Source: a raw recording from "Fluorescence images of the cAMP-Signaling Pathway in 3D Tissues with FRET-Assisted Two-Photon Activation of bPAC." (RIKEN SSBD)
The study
2pabPAC fuses the light-activated adenylyl cyclase bPAC to mTFP1, a two-photon antenna meant to pass energy to bPAC by FRET, so that cAMP production can be aimed at chosen cells in 3D tissue. PKA activity is read with the FRET sensor Booster-PKA, in MDCK cysts and in the liver of sensor-transgenic mice.

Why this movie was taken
It is one of several liver recordings with 2pabPAC; others carry its Y72L mutant as control. Hepatocytes, in vivo (inferred), are imaged by two-photon at 1040 nm. Left: sensor brightness (grey). Right: same field, smoothed acceptor/donor ratio over the baseline median, shaded by brightness, from blue (0.85) through cyan, green and yellow to red (1.45 or more); higher means more PKA activity. Five runs of 5 frames, about 35 s apart: baseline 0-139 s; after local two-photon rounds one (215-352 s), two (433-573 s) and three (671-811 s; 3 cells per file name); after whole-field one-photon light (882-1021 s). A black frame marks each pause, when light was presumably given; exact times, doses and targets are unknown. Mean of 5 central planes 2 µm apart, background subtracted; 0.530 µm/pixel in the original 968 x 480 file. No motion or bleaching correction, so the ratio may drift.

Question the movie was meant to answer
Does PKA activity in hepatocytes change after local two-photon or whole-field light, and if so, where and when?

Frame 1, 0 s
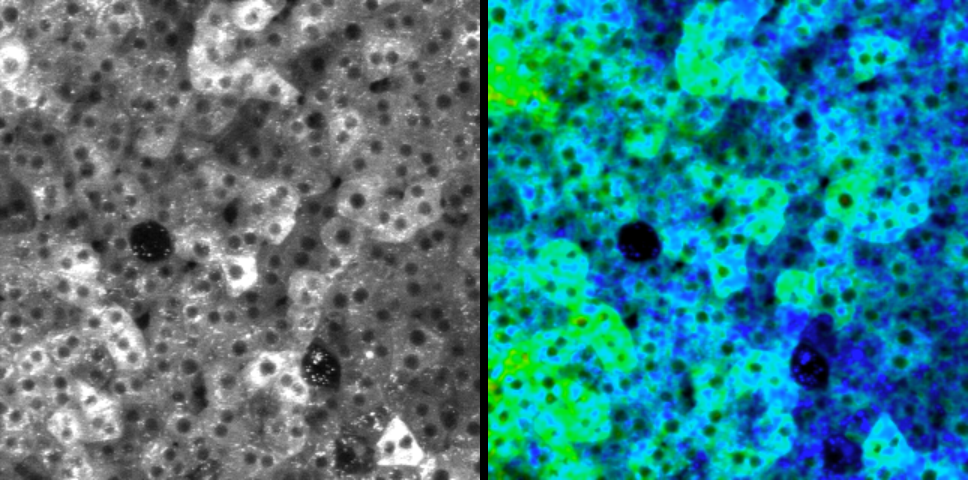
Hepatocytes fill this liver field as a sheet of tightly packed polygonal cells, many with two nuclei. The Booster-PKA sensor lies mainly in the cytoplasm, so the nuclei stand out as dark discs. Small dark gaps between cells are probably sinusoids. In liver generally, glucagon or adrenaline raises cAMP through the cell's own cyclases; cAMP frees PKA's catalytic subunits, which drive glycogen breakdown and glucose output, while phosphodiesterases end the signal. Here 2pabPAC should bypass the receptor and make cAMP in the cells given light. Hepatocytes are also coupled by gap junctions that can pass cAMP, so whether activity stays in the target cells is a real question.

Before stimulation, the tissue sits at a low to moderate ratio, with no isolated cell strongly activated. Sensor level varies from cell to cell: a few nearly black cells with bright specks probably lack sensor and show only autofluorescent granules, perhaps lysosomes or lipofuscin. The ratio is higher along one side of the field and lowest near two of those black cells, and strongly expressing cells often read higher than their neighbours. This may be real variation in PKA tone, but background light in dim cells or uneven optics could also produce it, so each cell's later change matters more than its starting value.

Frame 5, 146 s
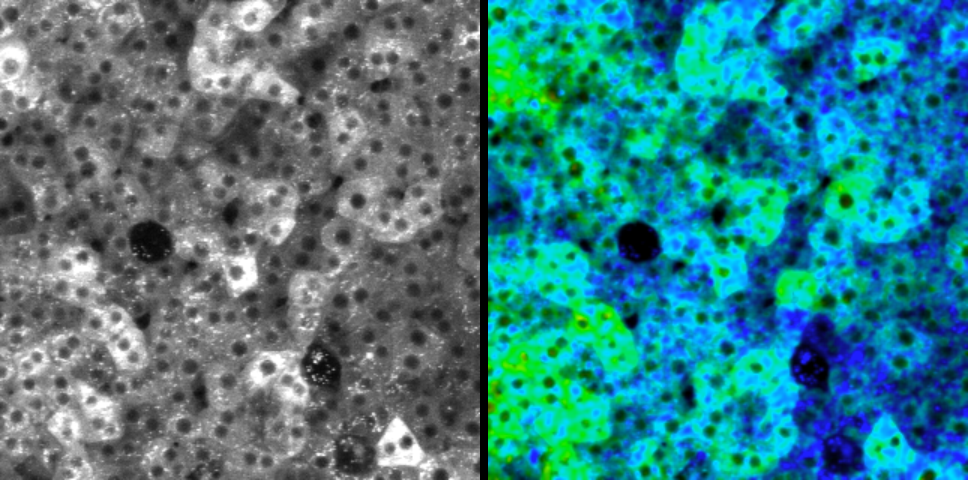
PKA activity holds nearly steady through the baseline, as expected if cAMP synthesis and breakdown, and phosphorylation and dephosphorylation of the sensor, are in balance. Hepatocytes that began with a higher ratio stay higher and those near the sensor-poor cells stay low. No cell switches on and no wave crosses the sheet. A few strongly expressing cells end slightly higher, including the elongated group on the high-ratio side, but these shifts are small, close to the frame-to-frame flicker, and could be drift.

The persistence shows that the cell-to-cell differences are not momentary noise, though it cannot separate real PKA tone from optical bias. Repeated 1040 nm imaging also produces no obvious activation, so the sensor can apparently be read without strongly driving 2pabPAC. Any constant dark activity of the cyclase would already be included in this baseline. A convincing response to the coming local light should therefore exceed these small fluctuations and follow cell outlines or spread from the targets.

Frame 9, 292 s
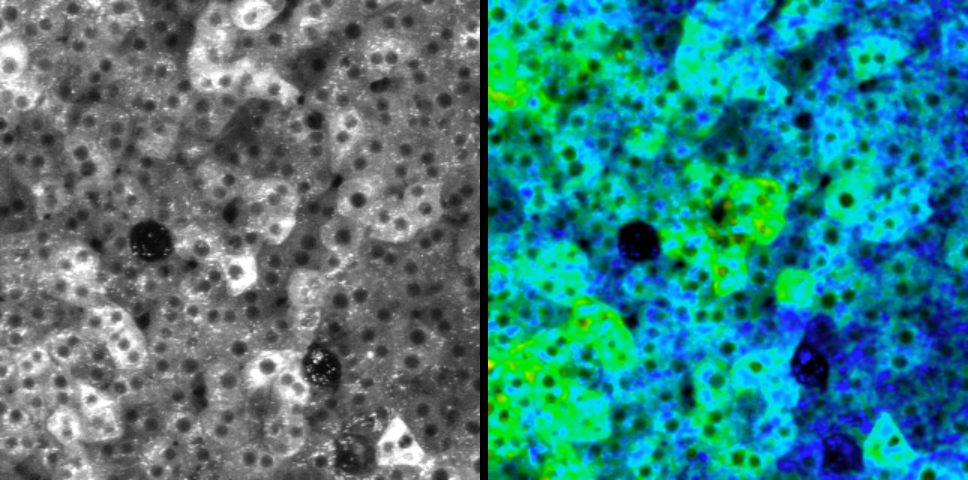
A cluster of neighbouring hepatocytes in the middle of the field has switched on PKA and is already switching it off. In the first frame after the pause the ratio has jumped well beyond the baseline flicker in several cells around a small dark gap, probably a sinusoid. Their outlines and sensor brightness barely change, which argues against movement or gross damage. Probably the local light drove 2pabPAC to make cAMP, which released PKA's catalytic subunits to phosphorylate the sensor; the rise itself falls in the pause.

The ratio then drops over about 70 s but stays above its starting level. This suggests that 2pabPAC has shut off, phosphodiesterases are clearing cAMP and phosphatases are resetting the sensor.

The patch fades in place, with a sharp edge along a strongly expressing cell, and no wave reaches distant cells. Several targets, stray light or early gap-junction spread could each explain its multicellular size. The slight rise on the high-ratio side could be drift.

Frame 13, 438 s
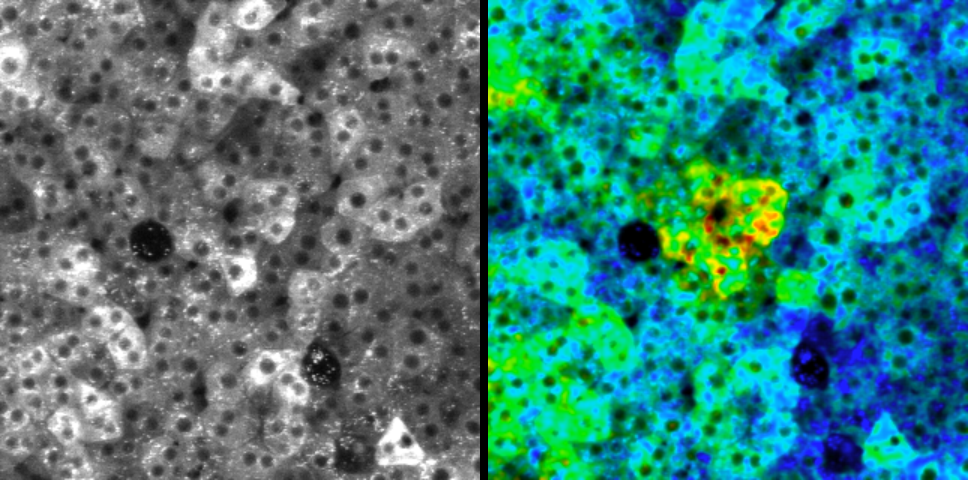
The same hepatocyte cluster has recovered most of the way and then switched PKA on again. From 292 to 365 s its ratio keeps falling more slowly, until about 15% of the first rise remains, as expected if phosphodiesterases and phosphatases have nearly undone the first pulse. By 438 s, just after the second pause, the strongly expressing cells beside the dark gap and the dimmer neighbours between them read far higher, probably because a second local dose drove 2pabPAC again; the rise itself is unseen.

The repeat in the same place argues for a light-triggered response over a chance fluctuation or drift, and shows that the cells can still make cAMP and the sensor was reset. Compared with the first frame after the first dose (219 s), the ratio has risen by about the same amount, close to 0.2, over an area only about a sixth larger, so the second response is much the same size as the first.

The border along the strongly expressing cell stays sharp, and the bright cell just beyond the cluster rises only about a quarter as much as the cluster, so spread through gap junctions looks limited so far.

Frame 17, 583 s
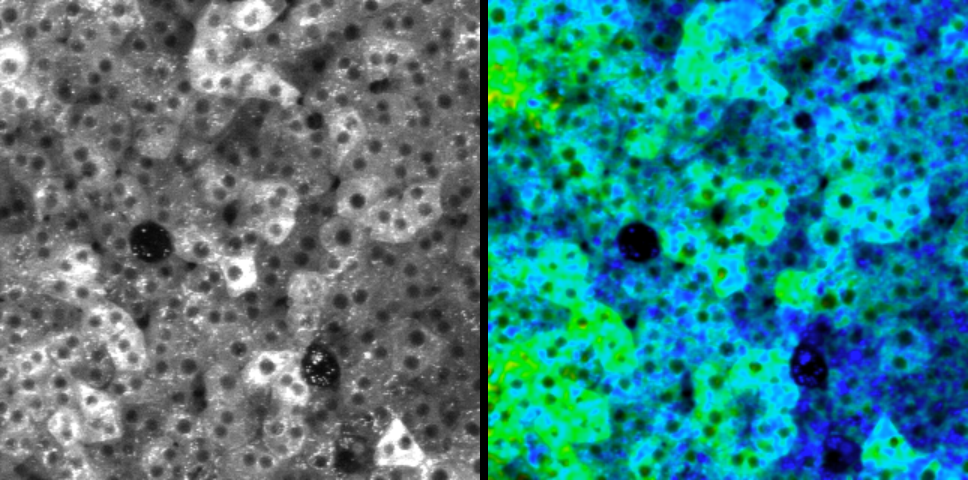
The activated hepatocytes switch PKA signalling off again, without passing it on. About 60% of the rise is left by 474 s and under 40% by 510 s, with a slower drift down to 583 s, and the half-time of roughly 50-55 s matches the first dose. In other cells, cAMP-gated currents driven by a brief bPAC flash fall by half in about 10 s (PMC8522238), so the tail here probably reflects phosphodiesterases clearing the last cAMP and phosphatases resetting the sensor; the ratio cannot say which step is slowest.

The dim margin looks as if it switches off first, but it started from a smaller rise. Margin and centre lose nearly the same fraction at each step, and so do dim and strongly expressing cells. The off-reaction therefore runs at a similar pace across the cluster, and only the size of the pulse differs, probably because the margin received less light or less cAMP during the pause. No rise moves outward as the centre falls, and the bright cell just beyond keeps only its slight elevation, so any gap-junction spread is too brief or weak to appear here.

By the end about a tenth of the rise remains. The strongly expressing cell beside the dark gap still reads high mainly because it began high. The cluster has room to respond again.

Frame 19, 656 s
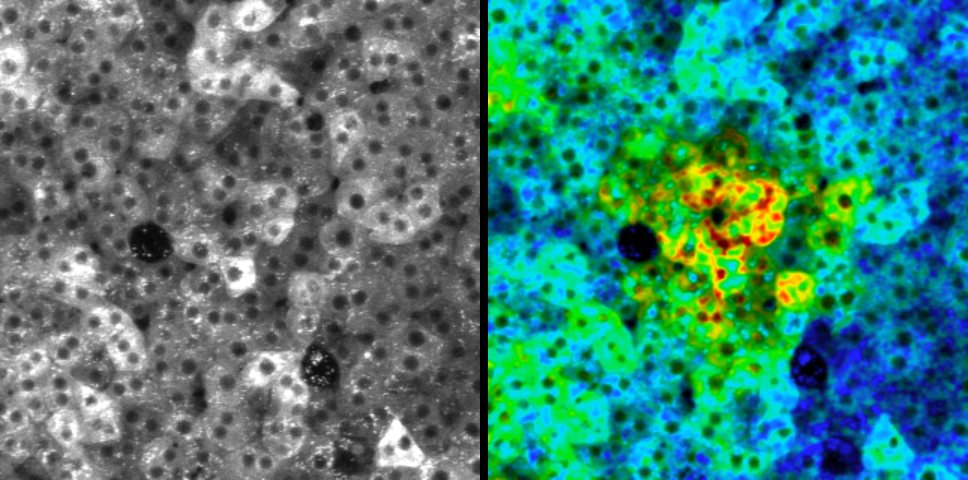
PKA has switched on a third time, and the response now involves many more hepatocytes. In this first frame after the third pause, the cells around the dark gap again read very high, and cells on every side have joined them, so the active area is about two and a half times that at 438 s and keeps the same centre. The core also rises somewhat more, by about 0.26 against 0.20. Probably 2pabPAC made more cAMP this time, after a larger dose or more targets, although the rise itself is unseen.

The file name suggests three targets, yet well over three cells respond, so either light or cAMP reached beyond them. The recruited ring is nearly continuous: strongly expressing cells beyond the low-ratio gap and the dim cells inside that gap rise by a similar 0.15-0.17, while cells farther out barely change. A rise that weakens with distance from one centre fits gap-junction passage of cAMP, which hepatocyte junctions can carry (PMC3887319), but equally fits stray light from a stronger dose. The brightest cell in the cluster rises no more than after the earlier doses, perhaps because its abundant sensor is harder to phosphorylate fully.

Sensor brightness is nearly unchanged and the high-ratio side has fallen slightly, so global drift cannot explain this local rise.

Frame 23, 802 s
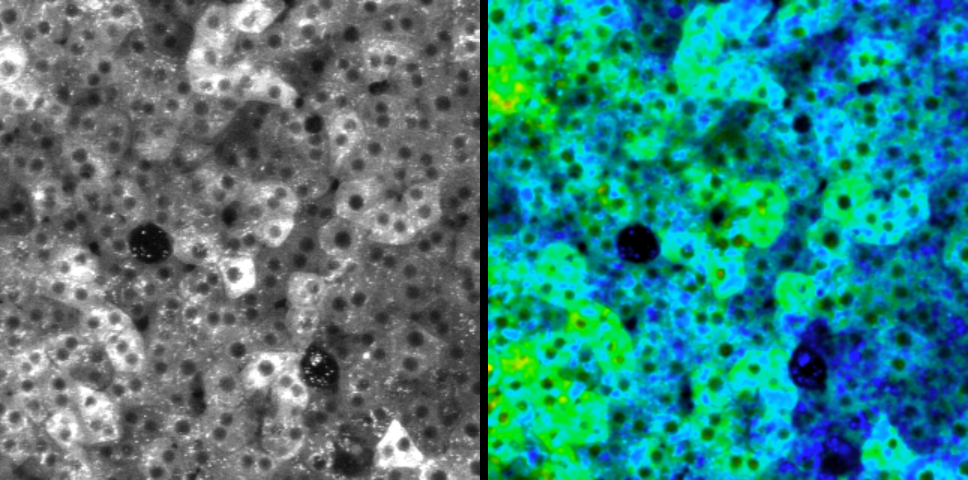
The hepatocytes shut down their largest PKA response about as quickly as the earlier ones, so clearance kept up with the bigger load. The cells of the original cluster lose half of their rise in about 60 s, against about 54 s before, then creep down to roughly a sixth of it by 802 s. Probably 2pabPAC had already gone dark-inactive, leaving phosphodiesterases to remove cAMP and phosphatases to reset the sensor, with no sign that either was overwhelmed.

The newly recruited outer cells drop a little faster at first, with a half-time near 43 s, as they might if cAMP leaked onward into quiet neighbours or if smaller pulses are easier to clear; by 802 s they hold about the same fraction as the centre. The strongly expressing cell beside the dark gap also keeps only that fraction, and looks raised mainly because it began high. The responders across the low-ratio gap fall with the centre rather than peaking later. Whatever reached them, stray light or cAMP through gap junctions, had therefore acted before 656 s, and their recruitment alone does not favour gap junctions.

Distant hepatocytes rise by only about 0.01 as the patch fades, equally on the high-ratio and low-ratio sides. With no moving front and no dependence on distance, drift is likelier than spread.

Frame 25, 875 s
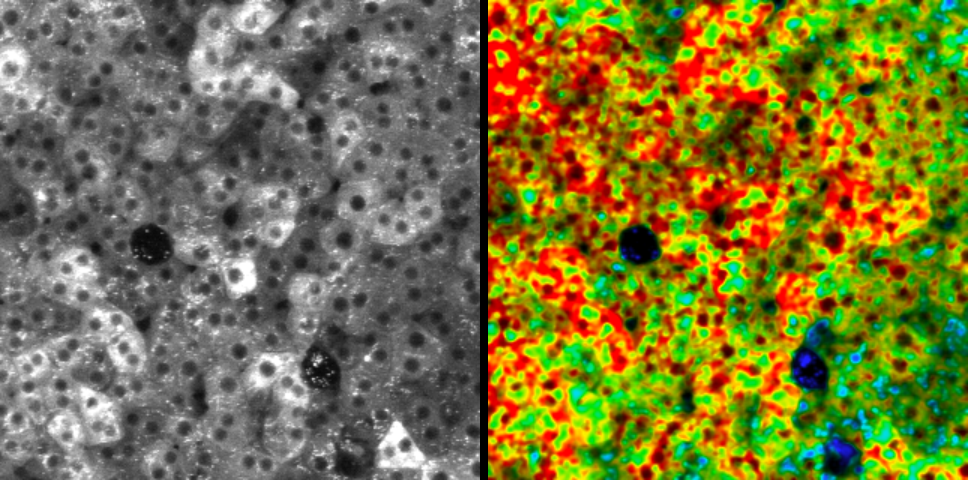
Nearly the whole hepatocyte sheet has now switched on PKA. In this first frame after the pause for whole-field light, distant cells that stayed near baseline after every local round read far higher, with a typical rise of about 0.3 and many near the top of the scale. One-photon light probably drove 2pabPAC in most cells at once. No front is visible, but the rise itself is unseen. These distant cells were able to respond all along, so the earlier confinement reflects where light or cAMP reached, not where the machinery existed.

The central cluster no longer stands out. Hepatocytes near the sensor-poor cells rise about as much as the rest, but remain lowest because they began lowest. Sensor brightness falls by only about 3%, arguing against gross bleaching. A direct light effect on the sensor could be excluded only in tissue without 2pabPAC; the Y72L mutant is thought to lack just the antenna, so one-photon light should still drive its cyclase.

The bright cell just beyond the cluster, nearly silent after the first two doses, now rises as much as its neighbours. Its sensor could have reported activation, so its earlier silence means that little cAMP was present there. The brightest cells rise somewhat less than others, perhaps because abundant sensor is phosphorylated less completely.

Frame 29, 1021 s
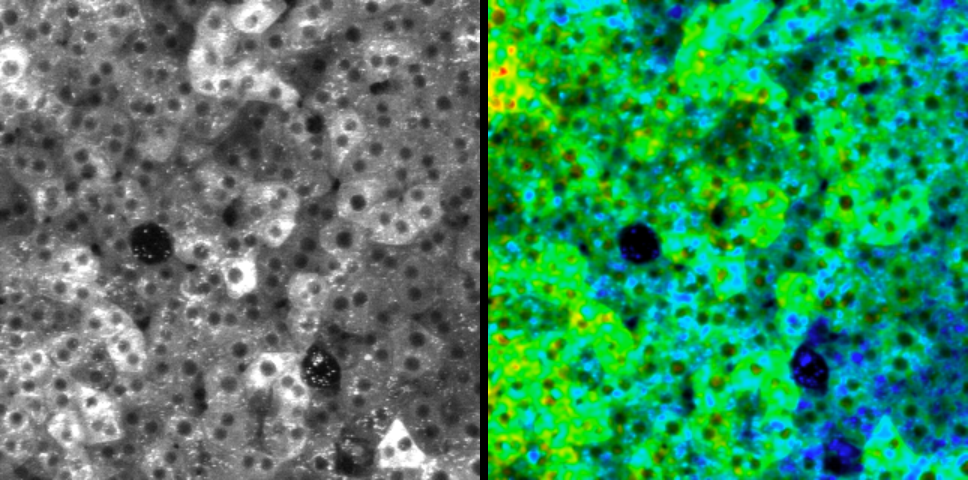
The hepatocytes switch PKA signalling off together, though more slowly than after the local rounds. The ratio falls steeply across the sheet by 912 s and again by 948 s, then more slowly to 1021 s. It fades in place with no travelling front, while sensor brightness returns to its starting level, as expected if phosphodiesterases clear cAMP and phosphatases reset the sensor once 2pabPAC goes dark.

Half of the rise is lost in about 75 s, against 45-60 s after local light. The cells of the central cluster show the same slowing, so it belongs to the stimulus and not to which cells are counted. Active neighbours offer little sink for cAMP, which would slow the fall if gap junctions normally help to drain a local pulse. A larger cAMP load that keeps phosphodiesterases busy for longer would do the same, and the movie cannot separate them. Clearance inside each cell must still do most of the work, since the whole sheet recovers together.

Strongly and weakly expressing cells lose the same fraction at every step, so sensor level does not set the pace of recovery.

By the end the starting spatial pattern has re-emerged, high on one side and low near the sensor-poor cells, but nearly every cell is still raised, with about 30% of the rise remaining. Recovery is under way and incomplete.

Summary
Hepatocytes set PKA activity by balancing cAMP synthesis against phosphodiesterases, and sensor phosphorylation against phosphatases. At 0-146 s the sheet held a steady, uneven baseline. After each local light round, a central group around a small dark gap, probably a sinusoid, read high in the first frame (about 219, 438 and 656 s). The first two responses were nearly alike; the third covered about two and a half times the area around the same centre. Each lost half of its rise in roughly a minute, at a similar pace in strongly and weakly expressing cells, and 10-17% was left at the end of the run. After whole-field light, nearly the whole sheet read high at 875 s and declined together, more slowly, with about 30% of the rise left at 1021 s. The likely chain is light, 2pabPAC, cAMP, PKA, then reversal as the cyclase goes dark. No travelling front appeared.

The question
Yes: PKA activity rises after both kinds of light. Local rounds raise it in the central cluster, with the first frames at about 219, 438 and 656 s, and whole-field light raises it nearly everywhere (875 s). All four responses are transient. The repeated return to one place, with distant cells little changed, makes drift an unlikely explanation.

The movie answers where and when only partly. Onsets fall inside the pauses, targets and doses are unknown, and more than three cells respond, so single-cell precision is not shown. In two recordings with the Y72L mutant, thought to disable the antenna, local light gave at most a faint rise (about 0.05 in one, none in the other), while whole-field light still raised the sheet. That supports a need for the antenna under two-photon light, if doses were comparable. Y72L keeps the cyclase, so it does not exclude a direct light effect on the sensor. In another 2pabPAC recording a sharply bounded group of sensor-bearing cells stayed flat after whole-field light, which argues against such an effect if light reached them.

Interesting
1. The third local round activates a nearly continuous ring beyond the cluster, weaker with distance and including dim cells. This could be gap-junction passage of cAMP, stray light from a larger dose, or a secreted signal, as when prostaglandin E2 spreads PKA activation radially in MDCK cells and mouse epidermis (PMC10945702). Recruitment is clear, its cause is not. Test by imaging during light with mapped targets and mTFP1 levels, with and without a gap-junction blocker.

2. The whole-field response fades more slowly than the local ones (half-time about 75 s against 45-60 s), even in the cells of the cluster. Perhaps the cAMP load was greater, or active neighbours offered no sink. I am fairly sure of the difference here, but in two other 2pabPAC recordings local responses also faded slowly, with about 40% left after two minutes, so it may not be general. Test with graded doses, longer recording, a gap-junction blocker and phosphodiesterase inhibition.

3. Nuclei read higher than the surrounding cytoplasm throughout, by about 0.05 already at 0 s, and they rise and fall with it. The offset is therefore no sign of PKA lingering in nuclei, and may come from background in dim regions. After whole-field light it widens by only about 0.01, too little to interpret. Test with a nuclear-targeted sensor and a phosphorylation-dead version.

